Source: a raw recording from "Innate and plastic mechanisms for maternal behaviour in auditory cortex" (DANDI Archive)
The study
The authors image calcium in excitatory or inhibitory neurons of the auditory cortex of female mice while playing pure tones, recorded pup distress calls, or calls morphed to be faster or slower. They ask how much of the cortex's sensitivity to pup calls is innate, and how experience with pups and oxytocin shape it.

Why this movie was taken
It is one of many recordings, made at baseline and at several times during co-housing, to compare responses to sound. This C57BL/6 virgin female was co-housed with a mother and litter, tested for retrieval every 12 h, and imaged 48 h after she first retrieved pups. Pure tones in half-octave steps were played; sound times are not stored, so no change can be tied to a tone. One grey panel, in vivo: a calcium indicator (not named) in excitatory neurons; a cell brightens as calcium rises with firing. It is an excerpt, raw frames 951-1184 of 1450, 0 to 58.62 s, 230 frames, about 3.9 per second. A running mean of 5 frames (1.3 s) and 1.1 px smoothing blur brief events. Contrast is fixed, gamma 0.85, enlarged 1.5-fold. Fine flickering grain is photon noise. Motion and bleaching are not corrected; the picture may be rotated or mirrored. Scale not recorded.

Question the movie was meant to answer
Do excitatory neurons change their calcium signal while tones are played, and which cells, how strongly and how often?

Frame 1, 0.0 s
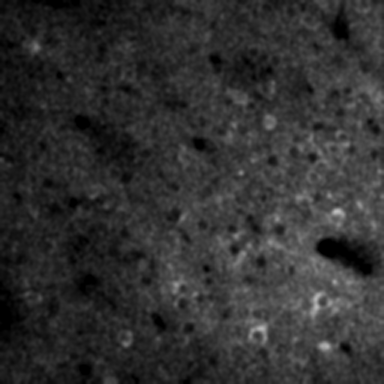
This is a sheet of auditory cortex in a living mouse, where excitatory neurons receive sound-driven input from the thalamus and from one another. When such a neuron fires, voltage-gated channels admit calcium, which binds the indicator and brightens the cell; pumps and buffers then clear it, typically over a second or so. Each neuron usually prefers certain frequencies, so tones should recruit sparse, differing subsets. The experiment asks which cells respond, how strongly and how often, in a female whose cortex may have been reshaped by pup experience and oxytocin.

At the start, most of the population looks quiet. A few somata stand out as rings, because the indicator fills the cytoplasm but is largely kept out of the nucleus. A few others are filled discs, perhaps because the indicator has entered the nucleus or the optical plane grazes the cytoplasm. One frame cannot separate raised calcium from high indicator expression. The diffuse glow between them is neuropil, the pooled axons and dendrites, with short bright segments that are probably dendrites. The large elongated void is most likely a blood vessel, which carries no indicator; smaller dark spots are probably capillaries, unlabelled cells or nuclei of dim neurons.

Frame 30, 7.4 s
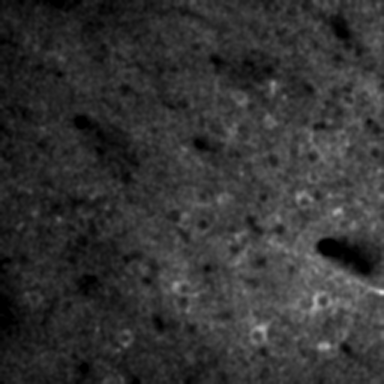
One small cellular element fires strongly while most of the population stays near baseline, the sparse activity expected of cortical excitatory neurons. Calcium in this short, narrow, two-beaded structure jumps between 2.6 and 3.6 s, then falls through 4.9 and 6.1 s to near its earlier level by 7.4 s. A fast rise and slower fall fit entry through voltage-gated channels during a burst, followed by pumping and buffering. Its narrow shape and lack of a ring suggest a dendrite, or the edge of a soma, so its parent cell cannot be identified. A tone may have driven it, but sound times are missing.

A second cell is winding down meanwhile. The compact body at the far edge, bright from the first frame, drops to near background between 3.6 and 5.1 s while the surrounding tissue stays in register, so it was probably active at the start and is clearing calcium. A few distant puncta also flash near 3 s.

By 7.4 s a thin process has appeared beside the large vessel, probably a dendrite or axon. This is less certain: nearby somata change outline at the same time, one ring sharpening and another shrinking to a spot, so the tissue has probably shifted slightly in depth. The persistent bright rings barely change, which favours high indicator expression over new firing.

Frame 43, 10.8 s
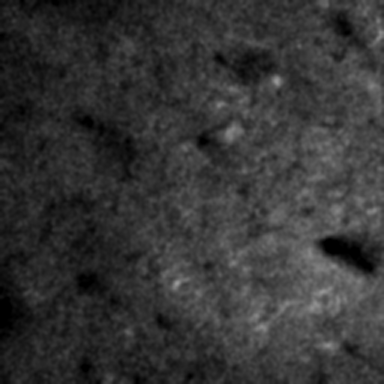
The main change is mechanical: the tissue slides through the imaging plane, so a different depth of cortex replaces the one followed so far. Until about 9.2 s the somata largely hold their outlines. Between 9.7 and 10.8 s the rings and dark nuclei blur or vanish across the population, a filled soma-like body emerges beside a small dark void, and the large vessel's profile narrows. Local firing would not erase nuclei and reshape a vessel together. The animal probably moved, displacing the brain within the skull.

A thin process linking two ring-shaped neurons, clear at 9.7 s, is therefore probably a dendrite or axon entering the plane, and the new soma cannot be counted as a response.

Earlier, the vessel-side process fades by 8.4 s while its neighbours stay sharp, which makes a brief calcium transient more plausible than before. Small puncta at 7.9-8.4 s could be active neurites, but they last about as long as the averaging window, so one displaced raw frame could also produce them.

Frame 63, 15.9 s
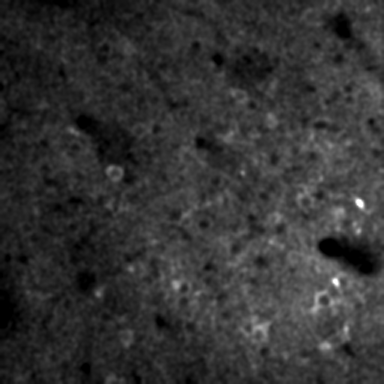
The cortex keeps shifting through the imaging plane, then settles, so most changes here reflect which cells are in view rather than which are firing. The soma beside the small void is bright to 11.5 s, nearly gone at 12.5 s, back by 14.1 s and fading at 15.9 s. A different soma, at the edge of the irregular dark area, appears at 12.5-13.3 s, when the tissue briefly swings part of the way back, and is lost by 14.1 s as it is displaced again. Their alternation with the movement fits changing depth better than firing, although the second soma could also have fired.

From 15.1 s ring-shaped somata and dark nuclei sharpen across the population, and the large vessel broadens again by 15.9 s, so the tissue is returning toward its resting position.

As it settles, several elements light up. A ring-shaped soma beside the elongated dark region emerges from about 15 s. Nothing bright was visible in its place before the movement, only a faint dark disc that is probably its nucleus, so it may be firing. Two compact elements near the large vessel become intensely bright between 15.1 and 15.9 s, far above neighbouring rings. They are smaller than somata, so probably active dendrites or soma edges. Because all of these appear during refocusing, bright structures entering the plane remain possible; a decay while neighbours stay sharp would favour calcium.

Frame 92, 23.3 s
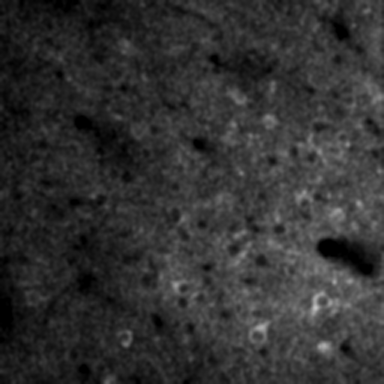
Two compact elements flanking the large vessel now behave like active neurites. Both stay intensely bright to 17.2 s and dim by 18.4 s, the lower one further. Both are weaker at 19.5 s, surge again by 20.7 s, and fade through 22.0 s to near background by 23.3 s. Nearby ring-shaped somata and the vessel keep much the same outline, so the decay and second rise favour repeated calcium entry and clearance over refocusing. Their shared timing, joined by a small third spot beside the vessel, suggests branches of one neuron or neurons with common input, perhaps sound-driven. They may be apical dendrites cut in cross-section.

Another set of neurites fires between these bursts. Farther away, separated thin processes and a soft body brighten together from about 17 s, peak near 18 s, and the processes are largely dark again by 19.5 s, while the body fades more slowly. Dark nuclei and small vessels among them hold their places, so a joint calcium transient explains this better than depth. They are probably branches of one neuron: in visual cortex, layer 5 apical tufts show calcium transients shared across their branches (PMC6974354).

The ring-shaped soma beside the elongated dark region vanishes by 17.2 s, and a punctum by that region flashes near 20.5 s. Most somata show no clear transient.

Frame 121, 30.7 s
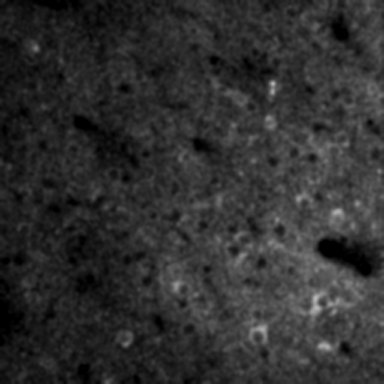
The two elements flanking the large vessel fire together a third time, which strengthens the case for real neuronal activity. Both rise by 24.6 s, peak near 25.9 s and are almost back to background by 27.1 s, while the vessel and neighbouring ring-shaped somata hold their outlines. The third spot that returned with them last time does not stand out. Their bursts begin roughly 4-5 s apart, which might reflect repeated sound input or an internal rhythm; without tone times these cannot be separated.

The narrow, two-beaded element that fired near 3 s is active again. It brightens by 28.2 s, at the same place and with the same beads, and stays raised through 30.7 s, though well below its first peak. The long plateau suggests continued or repeated firing, and the soma beside it changes little.

One ring-shaped soma sharpens at 28.2-29.4 s and fades by 30.7 s: either a weak transient or a slight focus change. At the distant edge, a compact spot is bright at about 27.6-28.7 s, and by 30.7 s a different one lights up, at the place of the body that was bright in the first seconds. Nuclei across the population stay sharp throughout, so brief firing in two separate elements is likelier than depth drift.

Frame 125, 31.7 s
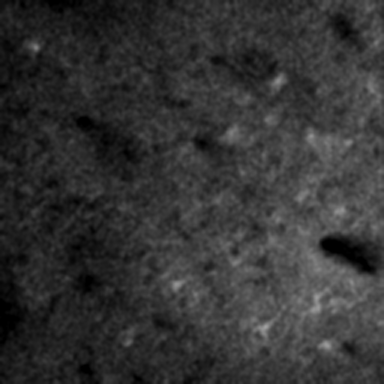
The cortex slides out of its resting plane again, so this interval reports brain movement rather than firing. Ring-shaped somata and dark nuclei are still distinct at 31.0 s, soften at 31.2 s and are mostly lost by 31.7 s, while the large vessel's profile narrows. The shift may have been abrupt, since averaging spreads any jump over about a second.

The tissue seems to have moved to much the same depth as near 10 s: the filled body beside the small dark void re-emerges, and a thin process again extends between two ring-shaped neurons near the vessel. Their joint return with the displacement supports the earlier reading that they lie just outside the resting plane. The animal probably made a similar movement, perhaps a postural adjustment or a startle, but behaviour is not recorded.

The beaded neurite gives way to a broader, oblique patch by 31.5 s, so its calcium decay cannot be followed. The two elements flanking the vessel show no new burst.

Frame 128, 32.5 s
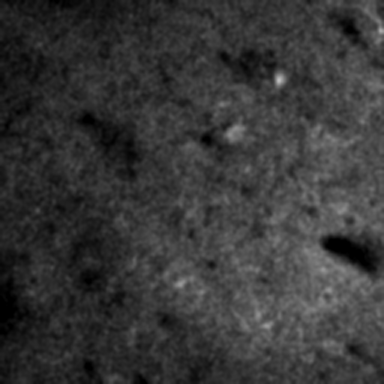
The cortex has not returned to its resting plane; it keeps moving through another depth, so the cells in view are still changing together. The thin process between the ring-shaped neurons fades steadily and is largely lost by 32.5 s, as do a compact body beyond it and a spot at the far edge of the population. Over the same second, the filled soma beside the small void becomes brighter and more sharply bounded, small dark profiles appear near the large vessel, and a thin process emerges near another void. Losses and gains spread across separate cells fit continued displacement, with averaging smoothing its time course.

The compact body beside the irregular dark area changes from a dim oblique patch to a bright round spot. It could be a soma cap or dendrite entering focus, or a neuron firing during the movement; neither can be excluded. Without the resting-plane neurons in view, no tone response can be assigned here.

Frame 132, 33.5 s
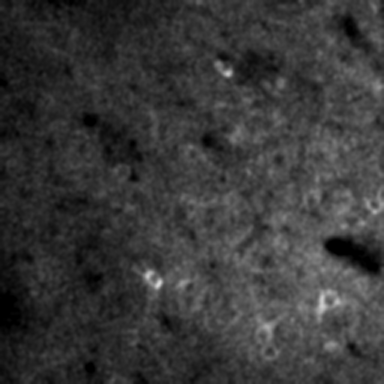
The cortex slides back toward its resting plane, and one or two neurons may be firing as it settles. From 33.0 s, ring-shaped somata near the large vessel regain their outlines, one with a short process that is probably a proximal dendrite. Small dark profiles sharpen across the population by 33.3 s. Meanwhile the filled soma beside the small void fades, as does the compact spot by the irregular dark area. Their shared loss makes a depth change the likelier explanation for that spot, though calcium clearance is not excluded.

A separate ring-shaped neuron, barely visible at 33.0 s and faint at 33.3 s, becomes intensely bright by 33.5 s, while the rings near the vessel change little over that last step. A compact element on the other side of the irregular dark area brightens with it. Their late, selective rise suggests calcium entry during firing, but continued refocusing could contribute. A decay while neighbours stay sharp would support activity.

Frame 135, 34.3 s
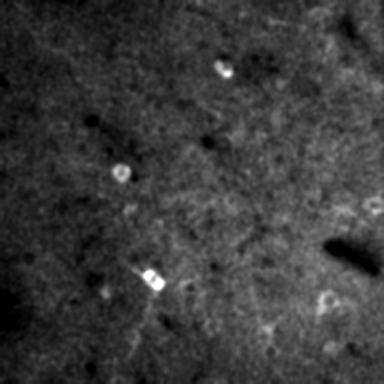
At least two neurons are now probably firing, the clearest somatic activity so far. The ring-shaped neuron that lit up at 33.5 s climbs steeply to 34.0 s and is brighter still at 34.3 s, while its nucleus stays darker. A short process and a longer, thin, beaded one become visible with the soma. They are probably its dendrites, where back-propagating spikes or synaptic input may admit calcium, although one could be the axon.

A second ring-shaped soma, beside a small dark profile, rises from barely visible to bright over the same interval, and the compact element by the irregular dark area brightens moderately. The large vessel keeps its outline and the rings near it soften or dim slightly, so general refocusing cannot easily explain these selective gains, though a small local depth shift could contribute. Averaging may have stretched an abrupt onset into this ramp. Common input, from a tone or from the preceding movement, could recruit these cells together; no decay is visible yet.

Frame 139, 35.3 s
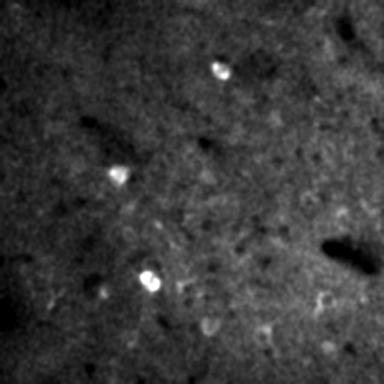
The three brightest cells stay lit while the cortex slips slightly in depth, so sustained calcium in them is plausible, but this interval does not prove it. The most intense neuron holds its signal for longer than the averaging window can explain, which would fit continued or repeated firing, or slow indicator decay. Its thin processes fade between 34.6 and 35.1 s. Dendrites can clear calcium faster than the soma, but loss from the plane is likelier here: the ring-shaped soma above the large vessel also disappears, a faint new ring-shaped soma emerges farther away, and the whole tissue shifts slightly sideways.

The second active soma changes from a ring to a filled, angular body and brightens, probably because the plane now cuts its cytoplasm beside the nucleus, so the gain cannot be read as extra firing. The compact element by the irregular dark area dips slightly at 34.6 s, then brightens into a paired-lobe oval that may be a small soma. None of the three shows a clear decay yet.

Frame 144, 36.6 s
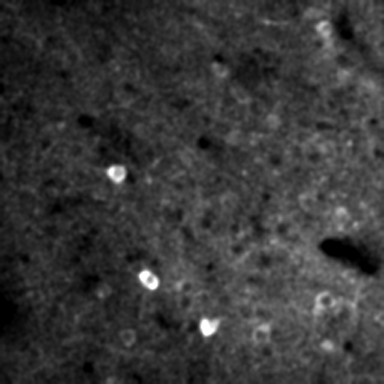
Another neuron has begun to fire while one of the earlier active cells winds down, so activity is passing through different members of a sparse group. The soma that was a faint, notched ring at 35.3 s brightens by 35.6 s and climbs to intense by 36.6 s, keeping its place and notched outline. A rise within an already visible soma favours calcium entry over a new cell entering the plane, though the cortex is still shifting slightly in depth.

The paired-lobe cell by the irregular dark area dims from 35.8 s to a faint remnant by 36.6 s. That is probably calcium clearance, but slight defocus could contribute, since a small spot and a short process elsewhere fade too. The most intense neuron stays lit, and its nucleus becomes clearer. The angular soma reopens into a ring, supporting the earlier view that its filled shape came from depth. The soma and thin process emerging near the upper vessel fit this same refocusing, so they cannot be counted as responses.

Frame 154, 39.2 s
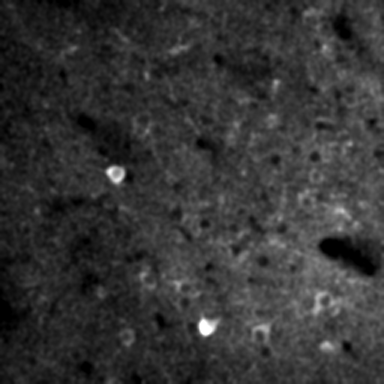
The neuron that fired first, and most intensely, is now clearing its calcium, giving the clearest somatic decay so far. Its cytoplasmic ring dims slightly by 37.4 s, falls quickly through 37.9 and 38.4 s, and is only a faint ring by 39.2 s. Its outline and dark nucleus stay in place, and the tissue around it has settled close to its resting plane, so the fall supports calcium extrusion and buffering after firing ended. The earlier sustained-firing reading is therefore stronger.

The notched and angular somata brighten a little further to about 37.9 s before easing, so the three cells do not switch off together. They may have fired for different lengths of time, or cleared calcium differently.

The soma beside the upper vessel fades between 37.4 and 38.9 s while its surroundings stay in register, so part of its brief brightening was probably calcium after all.

Near 38.7 s the scattered thin processes that flashed together near 18 s light up again, at the same sites and in step. Nuclei and small vessels between them do not change, so this is probably a second shared transient in the branches of one neuron, rather than a depth shift or a response of the whole network.

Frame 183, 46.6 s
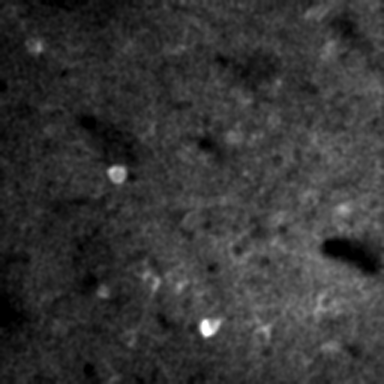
The angular soma appears to have fired again, adding calcium before its first signal had cleared. Its ring dips by 40.4 s, brightens through 41.7 s and stays high to about 45.3 s, with a faint process below it that is probably a proximal dendrite. The tissue sits in its resting plane meanwhile, with nuclei and ring-shaped neighbours sharp, so renewed calcium entry is likelier than refocusing. The notched soma remains intense throughout. That fits continued or repeated firing, but a signal this persistent could also reflect slow clearance or an unhealthy, calcium-loaded cell.

Several other elements fire in this stable interval. The compact body at the far edge, bright at the start of the movie and again near 31 s, rises from about 40 s and climbs to a higher peak near 45 s. The narrow beaded element brightens near 40.4 s and fades by about 42 s. A compact element beside the elongated dark region flashes only around 41.7 s, probably a brief neurite transient. The first neuron's faint ring brightens modestly at the same moment, then sinks to neuropil level by 45.6 s, leaving only its dark nucleus: this is how an inactive cell looks here while in focus.

By 46.6 s nuclei blur across the population as the cortex moves again. The angular soma's sharp dimming therefore cannot be read as clearance alone.

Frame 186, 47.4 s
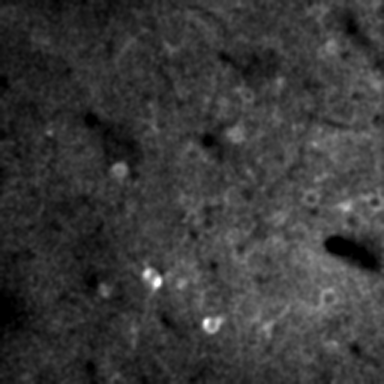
A neuron is probably firing again just as the cortex is carried away from its resting plane. Its soma is already faintly visible at 46.6 s with a thin process below, brightens modestly by 46.8 s, then climbs steeply to two intense lobes around a darker centre, probably the nucleus, by 47.4 s. Its position and process show it is almost certainly the cell that fired first near 33.5 s. That burst also accompanied a displacement, so movement-related input could drive it, as could a tone, or a change of plane could exaggerate it. The gain far exceeds that of neighbouring cells, which favours calcium entry.

The tissue slides sideways and in depth to its greatest displacement near 47.4 s. Most resting-plane nuclei are lost, other ring-shaped somata come into view near the large vessel, and the body at the far edge fades. The notched soma's nucleus opens up as it dims, and the angular soma loses its ring and fades to a soft disc. Depth change and calcium clearance probably share in both losses, and this interval cannot separate them.

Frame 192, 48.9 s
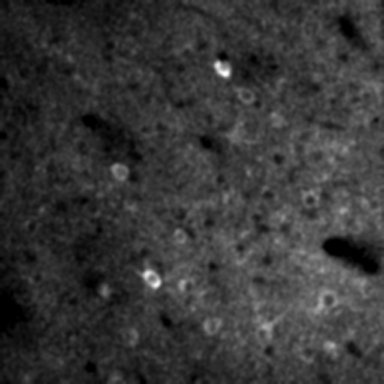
Another neuron has probably begun firing while the long-active notched one clears its calcium, so activity keeps passing through a sparse group. The soma at the edge of the irregular dark area is absent at 47.6 s, faint at 47.9 s and intense by 48.6-48.9 s. Its place matches the paired-lobe cell active near 35 s, and the soma glimpsed near 13 s, so it has now brightened after each of the three large movements. A nearby ring-shaped soma only sharpens modestly, so refocusing alone is unlikely to explain the gain; averaging could have stretched an abrupt onset into this ramp.

The notched soma falls steadily to a faint ring, keeping its outline while dark nuclei sharpen across the population as the tissue returns. Clearance therefore explains this fall better than depth, and a permanently calcium-loaded cell is less likely.

The neuron that refired near 47 s stays bright, its two lobes closing into a ring around the nucleus. The angular soma regains its ring, and the soft body beside the small void fades; both fit continued resettling in depth.

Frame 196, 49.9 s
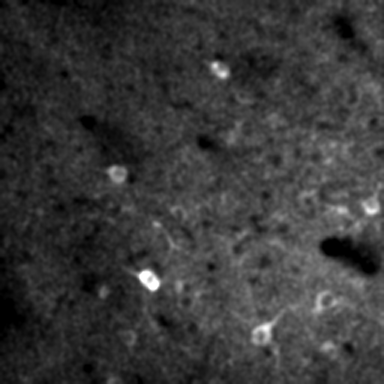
The neuron that refired near 47 s is still adding calcium, and several others brighten with it as the cortex keeps sliding back toward rest. Its cytoplasm nearly doubles in brightness from 48.9 to 49.9 s around a small, darker nucleus, and a short process, probably a proximal dendrite, becomes clearer. Continued firing would explain this, although a better-centred plane could exaggerate it.

Depth is still changing: the faint notched soma disappears by 49.4 s, two other ring-shaped somata lose much of their outline, and a thin, curved neurite emerges at 49.4-49.9 s. The notched cell's final loss is therefore not clearance alone.

Two more somata brighten during this exchange. One, with a tapering process that is probably its dendrite, opens into a distinct ring about twice as bright as it has been in the resting plane, so firing is likelier than refocusing. Another, above the large vessel, goes from faint at 49.1 s to bright by 49.7 s; firing is plausible, but entry into the plane could contribute. The angular soma gains modestly too. Their shared onset near 49 s suggests common input, or the common effect of the movement. The soma by the irregular dark area dims modestly, from early clearance or defocus.

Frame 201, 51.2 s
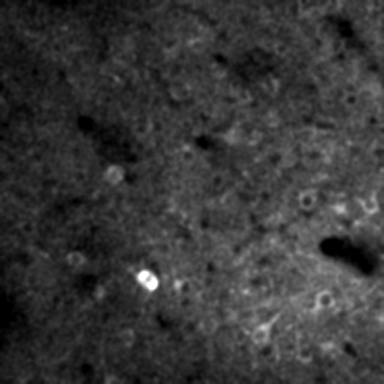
Calcium falls in several recently bright neurons and stays high in one, while the cortex makes another small excursion from its resting plane. The soma by the irregular dark area dims steadily after 50.2 s and is almost gone by 51.2 s. Clearance after firing probably contributes, but its outline is lost too, so it may also be leaving the plane.

The excursion swaps cells again: a ring-shaped soma near the large vessel sharpens, a faint ring emerges in a distant soma, and the thin, curved neurite fades away. The soma above that vessel thins from a bright cup to an open outline as the neurite goes. Because both came and went together, its rise at 49.1-49.7 s may have been displacement. Its fall is slower than its rise, however, which fits a calcium transient, so neither is excluded.

The soma with the tapering process loses most of its gain, returning toward its usual brightness, and the angular soma dims; both fit clearance with some defocus. The neuron that refired near 47 s stays intense, which fits continued firing or slow clearance; its process fades and its lobes separate again, probably through depth.

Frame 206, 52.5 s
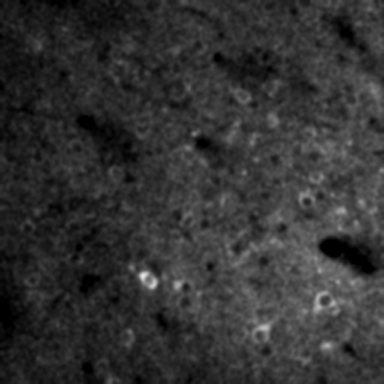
The neuron that refired near 47 s is now probably clearing its calcium, having stayed bright for about four seconds. Its cytoplasm is still intense at 51.5 s, starts to dim by 51.7 s and falls steadily through 52.5 s, leaving a distinct ring around a darker nucleus. The soma keeps its place and outline, and a compact spot beside it changes little, so calcium extrusion after firing has slowed or stopped is the likeliest cause.

The cortex now returns toward its resting plane, which limits that reading. Dark nuclei sharpen in several cells, the ring-shaped soma beside the large vessel becomes crisper, and a ring in a distant soma, clear at 52.0 s, is lost by 52.5 s. Meanwhile the tapering dendrite shortens, and the open outline of the soma above the vessel goes on fading. Its gradual decline, through a movement away and back, fits calcium clearance as well as displacement.

The angular soma drops from a filled disc to a faint ring, mostly by 52.0 s; clearance and refocusing probably both contribute.

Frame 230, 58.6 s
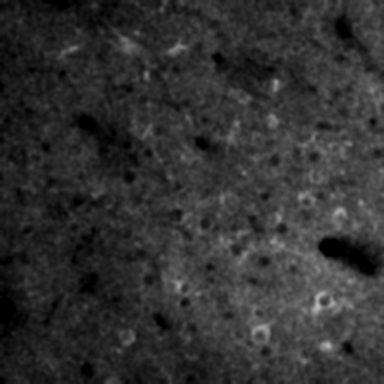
The neuron that refired near 47 s finishes clearing its calcium: its ring is much dimmer by 53.5 s, faint at 54.5 s, and by 56.6 s only its darker nucleus stands out against the neuropil, as it did before the cell first fired. The cell beside it keeps its bright edge and dark nucleus, and the tissue is back in its resting plane, so this is clearance rather than loss from view. A compact spot beside it brightens near 55 s and is gone by 56.6 s, probably a brief transient in a neurite, as is the return near 53.5 s of the thin process beside the large vessel.

The two compact elements flanking the large vessel also fire together again. Both are inconspicuous at 53.5 s, intense at 54.5-55.5 s, dimmer at 56.6 s and back near background by 58.6 s, while the vessel holds its outline. A short process near the lower one brightens with them. Their shared timing again suggests one parent cell or common input, but the long gap since 27 s weakens a regular 4-5 s rhythm.

The scattered processes that flashed near 18 and 38.7 s brighten together twice more, near 55 s and more strongly near 57 s. The dark nuclei among them stay put, so their branches probably share calcium transients, and depth drift is a poor explanation.

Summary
Excitatory neurons of auditory cortex receive thalamic and local input; firing opens calcium channels, and pumps and buffers then clear the calcium. Most cells here stayed near baseline while a few fired, in sequence or in small groups. A narrow beaded element fired near 3-4 s and again at 28-31 and 40 s. Two compact elements flanking the large vessel, probably neurites, rose together near 15-17, 20.7, 25.9 and 54.5-55.5 s. A scattered set of thin processes flashed in step near 18, 38.7, 55 and 57 s. The clearest somatic activity came at 33.5-53 s. One neuron rose from 33.5 s, cleared by 39.2 s, and fired again at 47-52 s. The angular soma, weakly bright near 15.5 s, was raised from 34 s with a second rise at 41-45 s, and the notched soma was bright from about 36 to 47 s.

The brain also moved, sideways and in depth, at 10-16, 31.2-36 and 46.5-52 s. Between these episodes it returned to nearly the same plane: nuclei and neurites at 37-46 s match those at 0-10, 20-31 and 53-58 s. The first and angular neurons lie in that plane, visible as dark nuclei when quiet, and the notched one was bright in it for about ten seconds. Their darkness before 31 s and after 53 s is therefore low calcium, not absence from view.

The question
The movie answers partly. A few excitatory neurons do change their calcium signal during the tone session, but none can be called tone-responsive because sound times are missing. The best somatic evidence is the first neuron's fall with outline kept in a steady plane (37.4-39.2 s), the angular soma's second rise (40.4-42 s), and the return of both cells to dark nuclei at the end. The onsets at 33-34 and 47-50 s are less secure, because the plane was moving. The paired elements offer four bursts, and another recording from this mouse at the same plane shows them firing together repeatedly. These signals far exceed neighbouring cells, but the brightest somata saturate the display, so peak strength cannot be read. How often cells fire is uncertain, since three movements hide cells, and silent cells may prefer other tones or fire too weakly to see.

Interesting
1. Firing after movement: a soma by the irregular dark area lit up after all three movements (near 13, 34-35 and 49 s), the angular soma did so near 15.5, 34 and 50 s, and the first neuron at 33.5 and 47 s. In other mice, running raises ongoing activity in many auditory cortical excitatory cells (PMC10499203), though suppression is also reported, so movement or arousal might recruit these cells. A tone could have caused both, or changing depth could exaggerate the onsets. Confidence is low to moderate. Behaviour video, volumetric imaging with a structural marker and silent trials would test this.

2. Neurites that fire as sets: the paired elements and the scattered processes each share timing, but the two sets differ from one another. Both sets recur in the other recording from this mouse, which supports real activity. Each may be branches of one neuron; shared transients across a tuft are known in visual cortex (PMC6974354). I am confident the paired elements are active, and fairly confident of the scattered set. The pair's silence at 27-31 and 37-46 s is real, because the plane was then in place; only the movements leave gaps. A z-stack or sparse labelling could trace parent cells, and tone-aligned repeats could test common drive.

3. Calcium raised for ten seconds or more: the notched and angular somata outlasted other transients. Repeated firing, slow clearance or high indicator load could explain it. Their recovery argues against permanently unhealthy cells. Confidence is high that calcium was prolonged, low on cause. Simultaneous cell-attached recording would separate spiking from clearance.

